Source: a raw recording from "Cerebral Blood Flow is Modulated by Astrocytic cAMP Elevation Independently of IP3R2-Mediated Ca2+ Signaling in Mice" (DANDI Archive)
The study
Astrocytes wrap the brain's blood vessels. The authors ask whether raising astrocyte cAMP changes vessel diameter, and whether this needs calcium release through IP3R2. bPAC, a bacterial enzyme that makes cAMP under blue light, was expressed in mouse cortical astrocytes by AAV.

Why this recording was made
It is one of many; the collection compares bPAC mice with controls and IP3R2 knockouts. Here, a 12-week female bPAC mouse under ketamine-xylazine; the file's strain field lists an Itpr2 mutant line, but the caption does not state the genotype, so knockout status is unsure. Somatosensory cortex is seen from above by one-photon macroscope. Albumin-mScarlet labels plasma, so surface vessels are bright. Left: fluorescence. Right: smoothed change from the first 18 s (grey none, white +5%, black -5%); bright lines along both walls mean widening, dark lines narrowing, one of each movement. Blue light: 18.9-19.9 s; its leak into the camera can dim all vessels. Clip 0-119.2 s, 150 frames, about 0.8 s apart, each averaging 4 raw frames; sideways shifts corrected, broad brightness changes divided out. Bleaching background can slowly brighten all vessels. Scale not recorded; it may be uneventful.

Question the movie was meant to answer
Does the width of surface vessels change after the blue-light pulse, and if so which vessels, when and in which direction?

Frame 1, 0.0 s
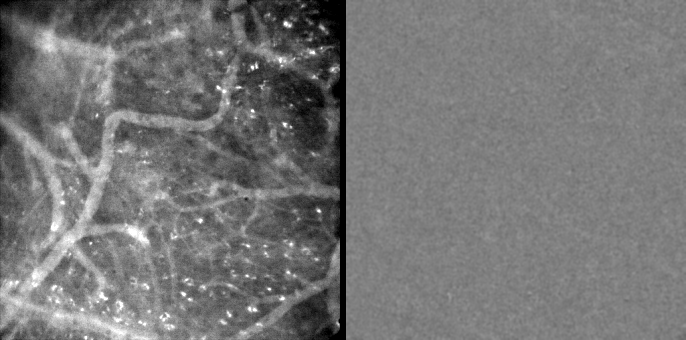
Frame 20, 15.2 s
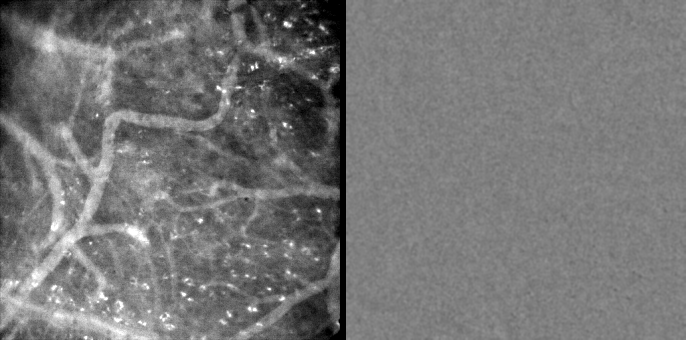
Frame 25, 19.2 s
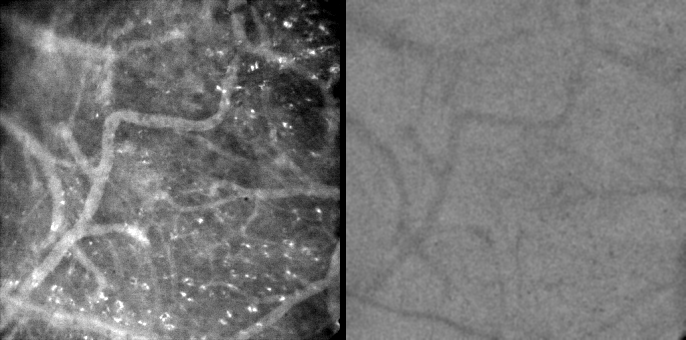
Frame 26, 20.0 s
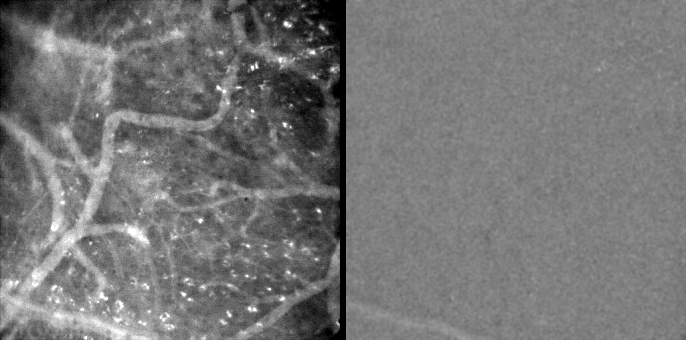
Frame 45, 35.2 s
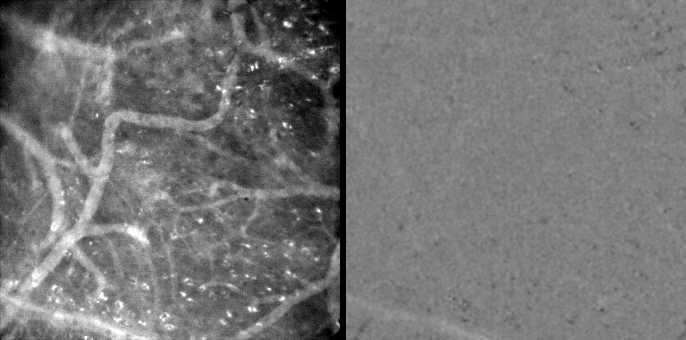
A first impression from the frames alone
Arteries that start wide barely respond to the bPAC pulse, which suggests the response depends on starting tone. Seen in frames: no sustained pair of wall lines appears along the trunk or its branches in the 99 s after the pulse. From the earlier notes: the trunk starts about 20-40% wider than in another recording of this field in the same mouse, where it widened by about 8%, while veins match within about 10%. Inference: smooth muscle already relaxed may mask an astrocyte cAMP signal, so starting width could decide whether an animal looks like a responder or a non-responder, and could be mistaken for a genotype effect. Raised CO2 under ketamine-xylazine, an after-effect of an earlier pulse, weak bPAC drive or IP3R2 loss remain alternatives.

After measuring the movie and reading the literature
Already-wide brain arteries barely widen after astrocyte pulse
In one mouse filmed twice at the same spot, brain-surface arteries that began about a quarter wider than in the other film hardly widened after a light pulse meant to raise cAMP in astrocytes, whereas in the other film they began narrower and widened by about 7%; this fits vessels already near their widest, but one pair of films cannot show that the width was the cause.

What is missing comes first. Whether a wide start causes a small response needs tone to be set, or many recordings compared at a known scale; neither is possible here. The evidence is one pair of movies of one mouse.

Within that pair the observation is solid. Recordings 185 and 186 overlay to within 0.3 px. In 185, 9 of 9 arterial segments start wider than in 186, by 9-40%, while five vein segments differ by 1-10%; wall sharpness is similar, so blur is not the cause. After the pulse the arteries of 186 widen by 6.9% on average, leaving their pre-pulse range about 6 s after the pulse, with 9 of 9 segments above 2%. In 185 the mean is 0.9% and 0 of 9 pass 2%. An imposed 3% or 8% widening of 185 is read back at roughly its size, and the absolute change differs as well, 0.10 against 0.57 px. Both movies were processed alike, but the excerpt ends 99 s after the pulse, so a later response is unseen.

Other bPAC movies also widen (3 of 3, counting 186; about 1.5-7%), and 0 of 2 controls do so comparably, though some control segments drift narrower, two are too noisy to use, and artery identity is uncertain.

I favour reduced dilatory reserve at about 50%. In 9 of 9 segments 185 starts wider than 186 ever becomes in its clip (smoothed peaks 0.79-0.95 of that width), and spontaneous fluctuation is smaller in 185. The further within-tree test did not settle it. Segments with more reserve dilate more in 186 (rho 0.75, p 0.02), but this falls to 0.50, p 0.21, with disjoint baselines and without one branch, and the same ratio tends to go with the tiny response in 185 too. It may mark reactive segments. Anaesthesia, CO2 or pressure could have altered tone and signalling together; unequal light dose and spontaneous drift remain open. The Rec1 label suggests that the wide recording came first, weakening the after-effect idea. Loss of IP3R2 alone cannot explain a change within one mouse.

The principle is known. Under the same anaesthetic, hypercapnic mice show smaller arterial dilations to touch and to a vasodilator (PMC7317444), and the same vessels keep or lose light-evoked dilation depending on anaesthesia (PMC5290324). What remains new is a same-vessel pair with an astrocyte bPAC pulse; I found no print report of it, but could not read the source paper. The practical message is a caution: report starting diameter with percentage change before comparing genotypes.

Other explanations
1) Common cause: anaesthetic depth, CO2 or pressure changed tone and, separately, signalling or coupling. For: free breathing under KX gives pCO2 83 mmHg and smaller dilations (PMC7317444). Against: only 7-9% wider there, arteries and veins alike; here up to 40%, arteries only. About 25%.
2) The pulse or bPAC acted more weakly in 185; not recorded. Does not explain the wide start but need not. About 10%.
3) The rise in 186 is spontaneous. For: one trial, 19 s of baseline, dip near 90 s. Against: pre-pulse 5-frame means span only -0.9 to +1.7%; excess starts about 6 s after the pulse; other bPAC movies widen. About 8%.
4) After-effect of an earlier pulse widened 185. Weakly opposed: 185 is labelled Rec1 and specks are dimmer in 186, suggesting 185 came first, but a focus difference could also dim specks. About 4%.
5) Blur, registration or processing: opposed by edge slopes, veins and imposed-widening test. Under 3%.
6) IP3R2 loss cannot by itself explain a difference within one mouse.
7) Direct blue-light dilation, known under KX (PMC5290324), could contribute to 186; two controls show no clear widening. It would keep a tone effect but remove astrocyte cAMP from it.

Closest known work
Nearest, opened in passages: PMC7317444. Same: KX mice; a wider, hypercapnic start goes with smaller arterial dilation to forepaw stimulation and acetazolamide. Differs: ventilation groups, no astrocyte stimulus, only 7-9% width difference; it also finds larger arteries dilate more, which concerns vessel size. Left as new: a same-vessel pair with a bPAC pulse, not yet shown to be caused by tone.
PMC5290324 (opened in passages): same arterioles dilate to blue light under KX (24%) but not isoflurane (1%); odour dilation falls from 24% to 12%. Same: state-dependent response in the same vessels. Differs: no bPAC; unequal loss means tone is not the whole account.
PMC10487464 (opened in passages): same plasma label and thinned skull, astrocyte Gq activation, little arteriole response. Differs: no cAMP manipulation or starting-width analysis in passages read.
PMC8339585 (abstract only): tone holds diameter at 50-80% of passive maximum, leaving room to dilate (peripheral arterioles).
PMC7556878 (abstract only): neural activity sets basal and evoked arterial diameter.

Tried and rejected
Blur or scale change as cause of the wide start: rejected. Insensitive measurement in 185: rejected by imposed widening. Larger-denominator effect: rejected by absolute change. First measurement of the wide 150 trunk (-3.7%) discarded because the window was too narrow and crossed bright specks; remeasured as about +2.6% with a wider window and another edge method, so this value is less certain. Within-tree correlation as proof of reserve: downgraded after leave-one-out and the 185 check. Absolute starting width across segments does not predict response either (rho 0.43, p 0.24). Starting tone between mice: not comparable without scale or reference. Speck fading as proof of order: downgraded.
Processing: 4-frame averaging (0.8 s) cannot hide a rise lasting tens of seconds, and both movies were processed alike. The clip covers raw frames 231-830 of 1600, so a widening later than 99 s after the pulse in 185, and the history before the clip, are unseen.

